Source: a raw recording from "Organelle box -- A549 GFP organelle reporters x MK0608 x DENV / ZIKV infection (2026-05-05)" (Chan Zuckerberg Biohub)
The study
Live A549 human lung adenocarcinoma cells carrying one GFP organelle marker and one mCherry virus reporter are imaged in 3D, with or without dengue or Zika virus, in MK-0608 (an inhibitor of viral genome replication) or its solvent DMSO.

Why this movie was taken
It is one of 16 fields of well C3, uninfected with 30 µM MK-0608; uninfected DMSO cells (well C2) are the vehicle comparison. Top left: GFP-TOMM20, mitochondrial outer membrane, a maximum projection that may not span the cells' whole depth. Top right: label-free phase, one plane. Bottom left: mCherry pAL40, a dengue infection sensor; from general knowledge, such sensors are anchored in the endoplasmic reticulum and move into the nucleus once cut by the viral protease. Bottom right: merge, GFP green, mCherry magenta. Spinning-disk confocal, 0.353 µm per pixel. Only 4 frames, at 0, 6, 12 and 18 h after the first, so cells can move, divide or detach unseen. Time since drug addition is not given. Fluorescence has fixed contrast and gamma 0.7; the brightest parts can saturate. Bleaching, drift and focus are uncorrected. Fields of one well may overlap.
Question the movie was meant to answer (inferred; the record states none): without virus but with the drug, what do the mitochondria, the sensor and the cell layer look like over 18 h, and do they change?

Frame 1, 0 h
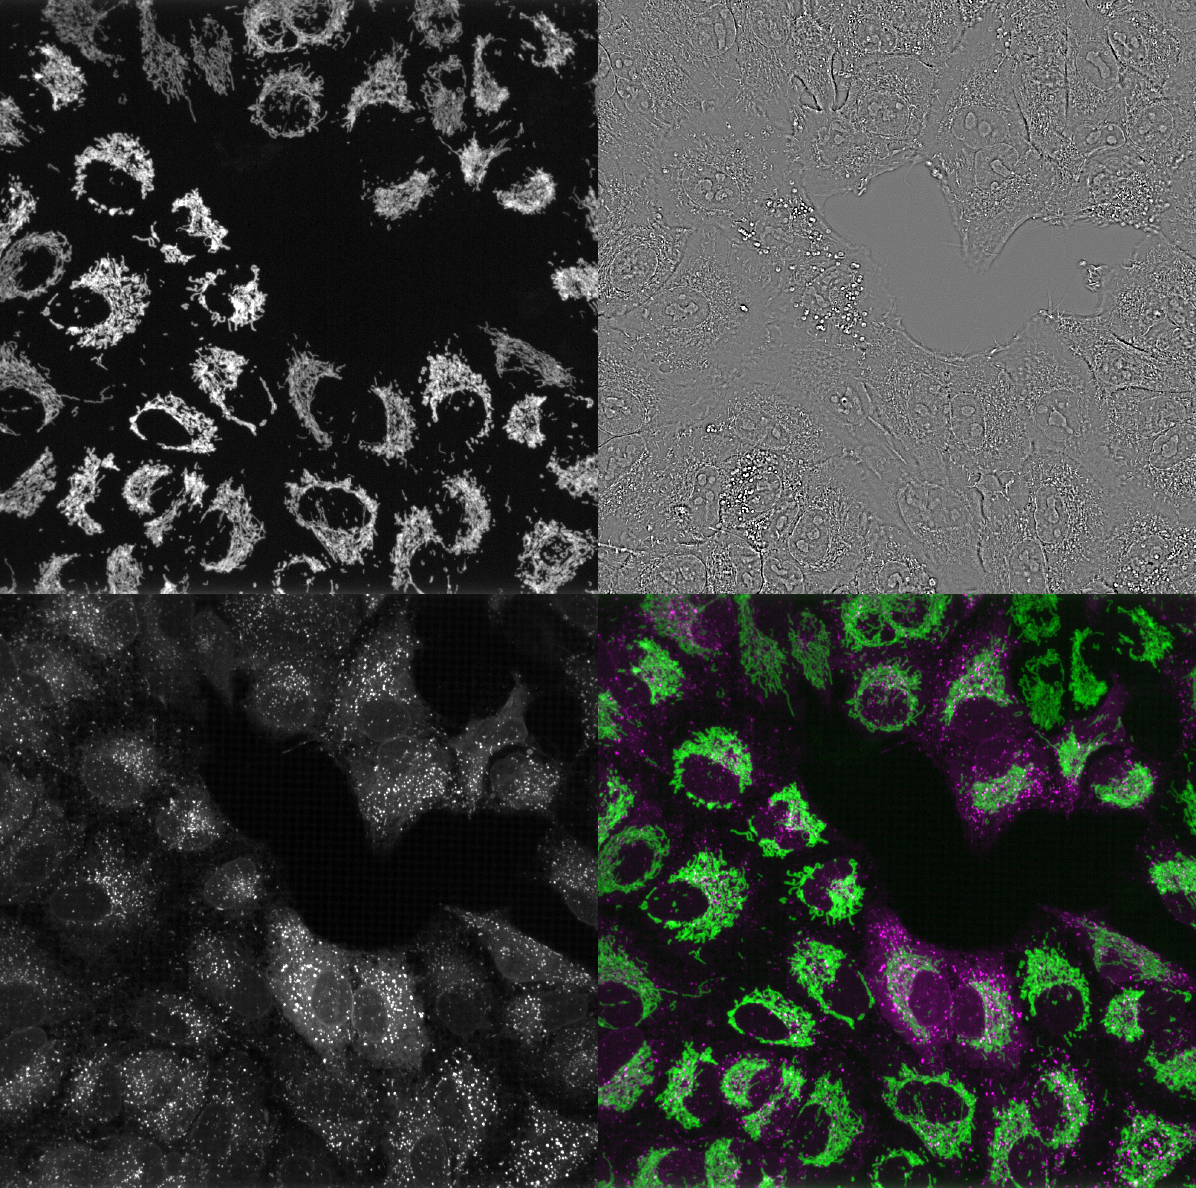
These A549 cells form a flat epithelial sheet around a cell-free gap, and they set the no-virus baseline for the drug. GFP-TOMM20 marks the outer membrane of mitochondria, which continually fuse, divide and travel along microtubules. The sensor should stay outside the nucleus, since there is no viral protease to cut it. MK-0608 is a nucleoside analogue whose triphosphate blocks the viral polymerase. Some related 2'-C-methyl nucleosides are also used by mitochondrial RNA polymerase, so mitochondria are a sensible place to look for off-target stress.

At this point the layer looks viable: cells are spread, nuclei and nucleoli are clear in phase, and thin lamellae border the gap. Mitochondria gather in crescents or rings around nuclei, often heavier on one side, probably near the microtubule-organizing centre. Many are threadlike networks, but some cells left of the gap have thicker, shorter elements, and two areas hold many refractile granules, perhaps lipid droplets or vacuoles. Without the DMSO field, neither can be assigned to the drug.

Sensor level varies widely, highest in two neighbours below the gap. Their nuclei do not outshine the cytoplasm, so nothing suggests cleavage. Bright cytoplasmic puncta are probably sensor in lysosomes, where mCherry resists degradation, or aggregates.

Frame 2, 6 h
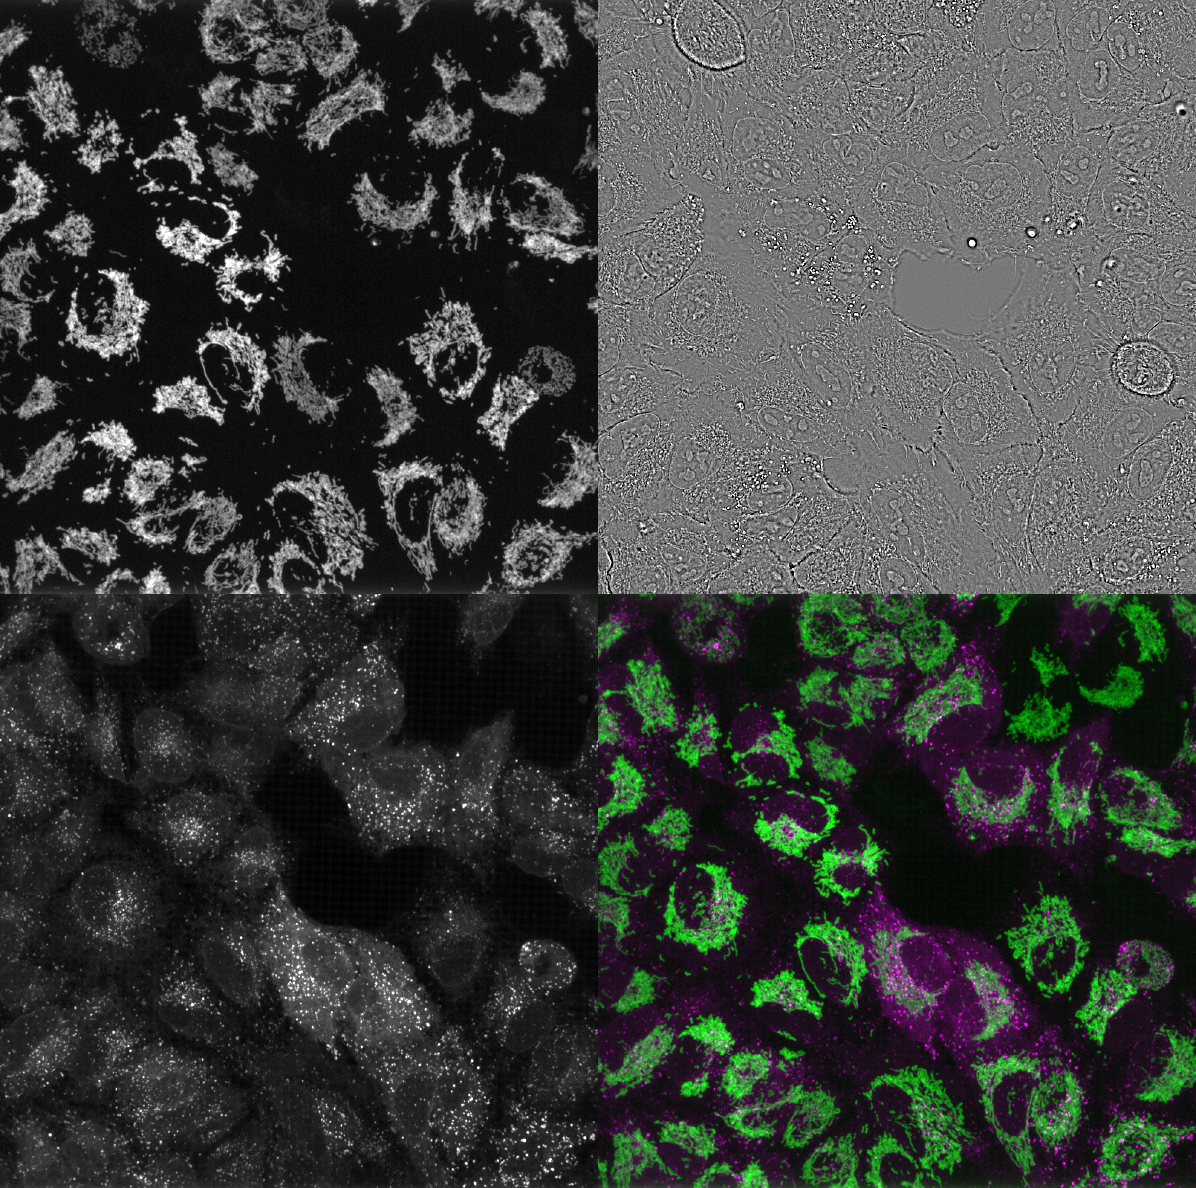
The epithelial sheet is closing its gap: over 6 h the cells around it have advanced and spread, shrinking the cell-free area from about 2,800 to 630 µm². This takes working actin-driven lamellae and cell-cell contacts, so the drug has not stopped migration. Spreading probably does most of the work, though cells born unseen could contribute.

Two cells, at the upper left and on the right, have rounded up. Their mitochondria lie dispersed as short pieces around a clear centre, and the sensor, with its ER membrane, is also excluded from that centre. This fits mitosis, with condensed chromosomes holding the middle and CDK1-driven Drp1 activity fragmenting mitochondria, although no chromosome marker confirms it. Their dim TOMM20 is probably mostly low reporter expression, because flat cells with similarly dim TOMM20 occupied both places at 0 h. The right-hand one was then a spindle-shaped cell bordering the gap.

Flat cells keep perinuclear threads and networks, with no layer-wide fragmentation or loss. Granular cells persist left of the gap, and the lower cluster is still there, only slightly more scattered. Sensor still shows no nuclear accumulation, including in the bright neighbours.

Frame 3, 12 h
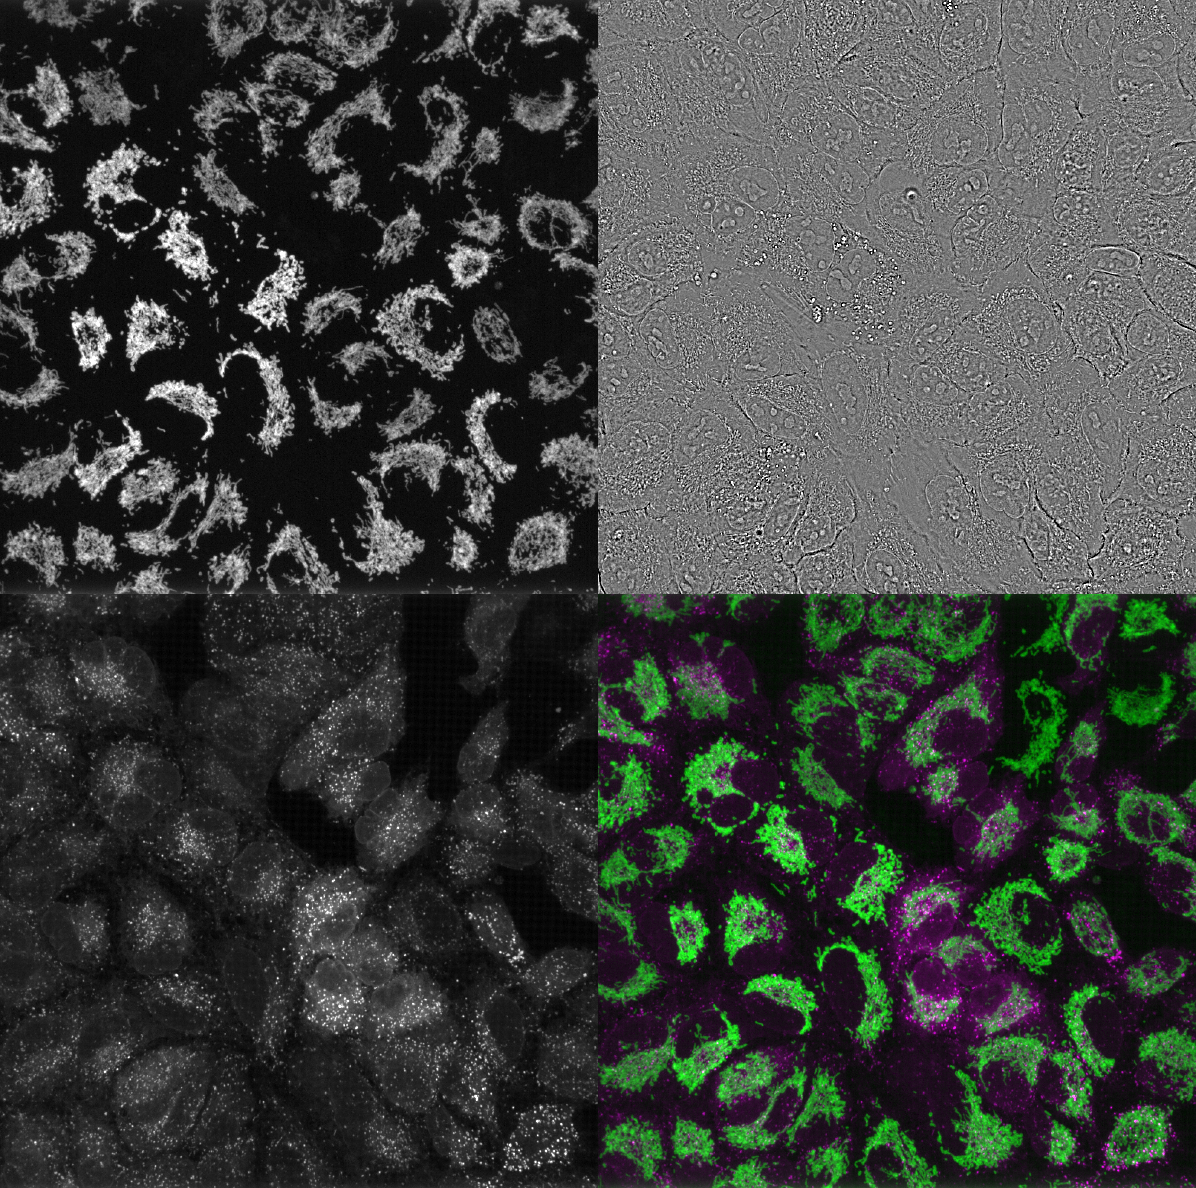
The epithelial sheet has closed its gap and is probably proliferating. Thin cytoplasm and a nucleus seen in phase now fill the former island, but TOMM20 and sensor stay at background there, so a cell expressing neither reporter has filled it. Where the right-hand rounded cell stood, two flat cells share its unusually dim TOMM20 and its sensor level, which makes completed division the likely outcome.

The two sensor-rich neighbours below the gap have been replaced by about four smaller sensor-rich cells, each with its own compact TOMM20 mass. Division of both is the simplest explanation, with daughters inheriting sensor and mitochondria, though mitosis went unseen.

Several nuclei are now lobed or split, outlined by sensor in the nuclear envelope, which is continuous with the ER. Near the upper-left rounded cell's place, a dim-TOMM20 cell has a nucleus of several lobes, possibly that cell after an imperfect mitotic exit. Left of the gap, another cell wraps its mitochondria around two large nuclear bodies and a smaller one. Faulty chromosome segregation or envelope reassembly can shape nuclei this way [PMC7289584], but indentation by crowding or the cell centre could also do it.

Mitochondria remain abundant, threadlike in many cells and short and thick in those left of the former gap. Sensor puncta persist without clear nuclear accumulation.

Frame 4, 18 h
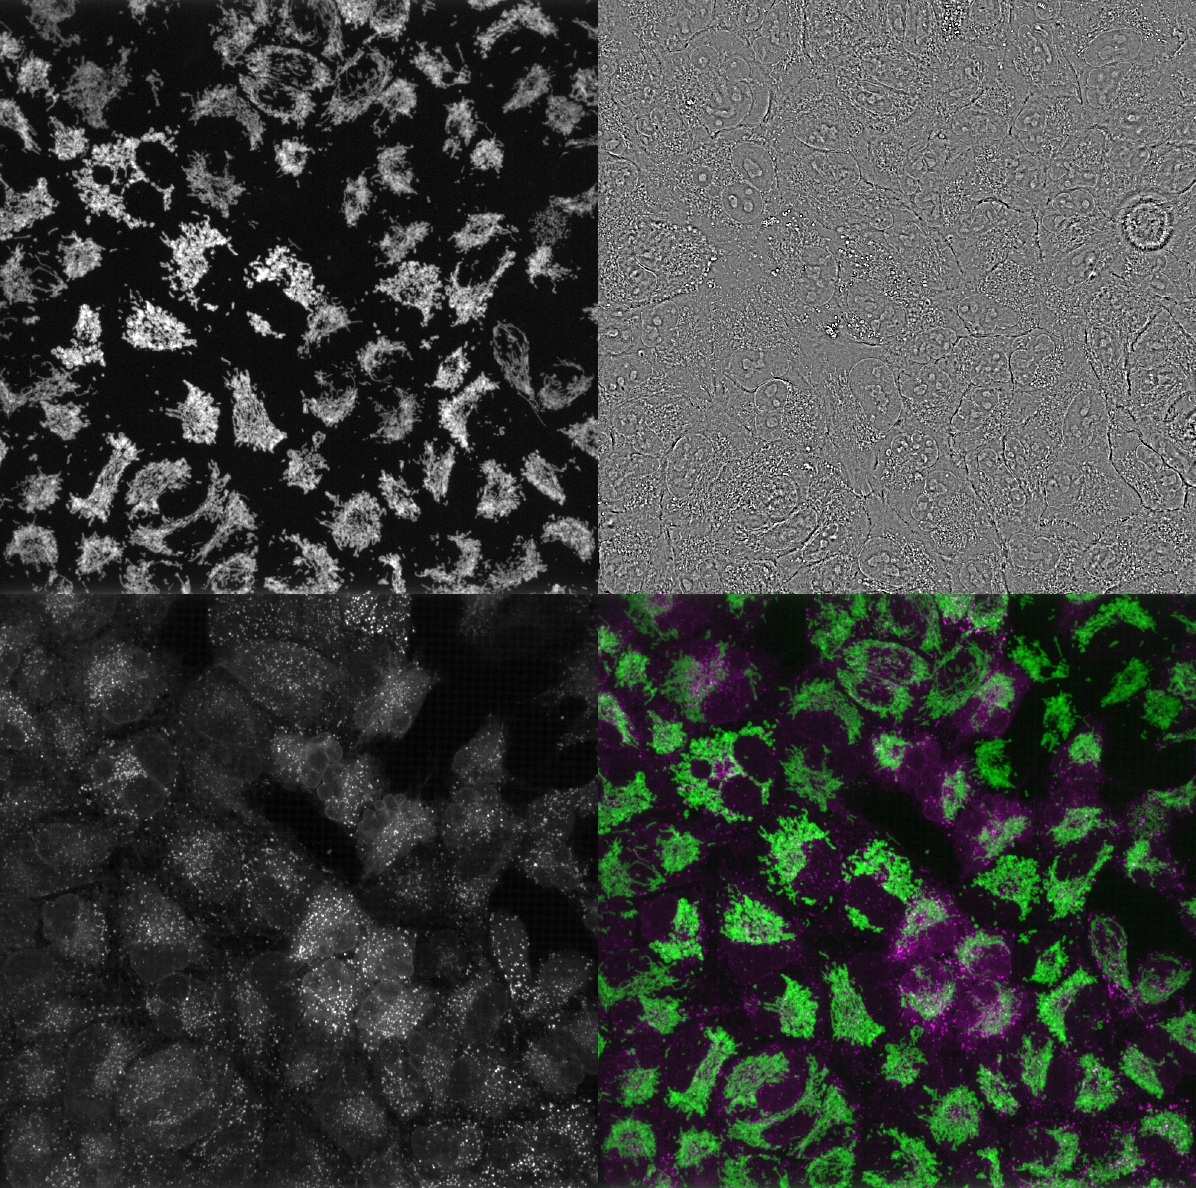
The epithelial sheet stays closed and keeps growing more crowded, still without obvious cell loss. TOMM20 masses are smaller and more compact beside nuclei, with a median area falling from about 280 to 225 µm². Division shares mitochondria between smaller daughters and neighbours leave less room to spread, so both probably contribute. One cell toward the right edge has rounded up, its TOMM20 dim and dispersed. It shows no distinct sensor-free centre, so mitosis is less certain here than in the earlier rounded cells; early mitosis or detachment are both possible.

Lobed nuclei are now conspicuous. Above the former gap, a row of small sensor-bright cells carries nuclei divided into several rounded lobes, some small enough to be micronuclei, and several nuclei in the sensor-rich group below are notched. This suggests errors at mitotic exit, or strong indentation in a crowded layer. DMSO fields also contain lobed nuclei at this time, so the drug need not be the cause.

Threadlike networks persist, especially in large cells at the top. Left of the former gap, mitochondria are somewhat shorter than at 12 h but not measurably thicker, so mild local fragmentation is possible and swelling is unsupported. The cell there with two large nuclear bodies and a small one persists.

The sensor-rich group shows no nuclear accumulation. Some cells with normal TOMM20 have almost no sensor, so reporter silence there would not mean absence of infection.

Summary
A549 cells form a migrating, probably proliferating epithelial sheet. Lamellae extend the cells into free space, while TOMM20-marked mitochondria gather beside nuclei and are reshaped by cell shape, fusion, fission and division. At 0 h the sheet bordered a gap of about 2,800 µm². By 6 h about 630 µm² remained, and two cells had rounded up around a centre free of mitochondria and sensor, probably in mitosis. By 12 h the gap was closed, its last part by a cell showing neither reporter. One rounded cell had been replaced by two with the same dim TOMM20, and about four smaller sensor-rich cells stood where two had been. By 18 h the sheet was more crowded, TOMM20 masses were smaller and another cell had rounded up. From 12 h, several nuclei were lobed or split into rounded bodies, most strikingly in small sensor-bright cells above the former gap. The sensor stayed largely outside nuclei with cytoplasmic puncta, as expected without viral protease. Migration and probable division therefore continued in MK-0608, without obvious cell loss.

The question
This movie answers it partly. The layer changes clearly: the gap narrows (0 to 6 h), closes (by 12 h) and the cells crowd (18 h). Mitochondria stay abundant; their median mass area falls steadily (about 340, 310, 280 and 225 µm²), while mean thread width stays near 0.9 µm, close to what this resolution can show. Sensor level varies between cells, but no frame shows clear nuclear accumulation, so this field gives a no-virus baseline. A related ER-anchored reporter enters the nucleus after protease cleavage [PMC9640912].

Three DMSO fields give a rough comparison. They also show narrowing gaps, mitotic-looking round cells, cytoplasmic sensor puncta, similar mitochondrial width and some lobed nuclei. Nothing here is therefore clearly due to the drug. The DMSO fields are sparser and the dosing time is unknown, so a moderate effect could be missed. Some 2'-C-methyl nucleotides inhibit mitochondrial RNA polymerase in vitro [PMC3499576], but TOMM20 is nuclear-encoded and reports outer-membrane shape, so loss of mitochondrial transcription or respiration could go unseen.

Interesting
1. Reporter level works as a lineage tag: two sensor-rich cells (0 and 6 h) become a group of about four (12 and 18 h), and one dim-TOMM20 rounded cell (6 h) becomes two (12 h). Daughters probably inherit both reporter and expression level. Fairly sure, although divisions were unseen. Test with nuclear-labelled tracking every 10 minutes.

2. Lobed and fragmented-looking nuclei become conspicuous at 12 and 18 h, after probable divisions. Oxidative stress during mitosis can deform reassembling nuclei [PMC6548778]; imaging stress, segregation errors, crowding or a drug contribution are all possible. Sure of the shapes, unsure of the cause. They occur in DMSO too, and seem commoner in the denser drug fields, though they were not counted. Test by counting with a chromatin and lamin label at matched density, in drug and DMSO, with an unimaged control.

3. Granule-filled cells left of the gap (clearest at 0 to 12 h) lie where mitochondria are short and thick, and shorter by 18 h. This could reflect local lipid storage, lysosomal vacuoles or metabolic stress. The association is tentative. Test with lipid-droplet and lysosome dyes, a membrane-potential dye and mitochondrially encoded protein levels, in drug and DMSO.

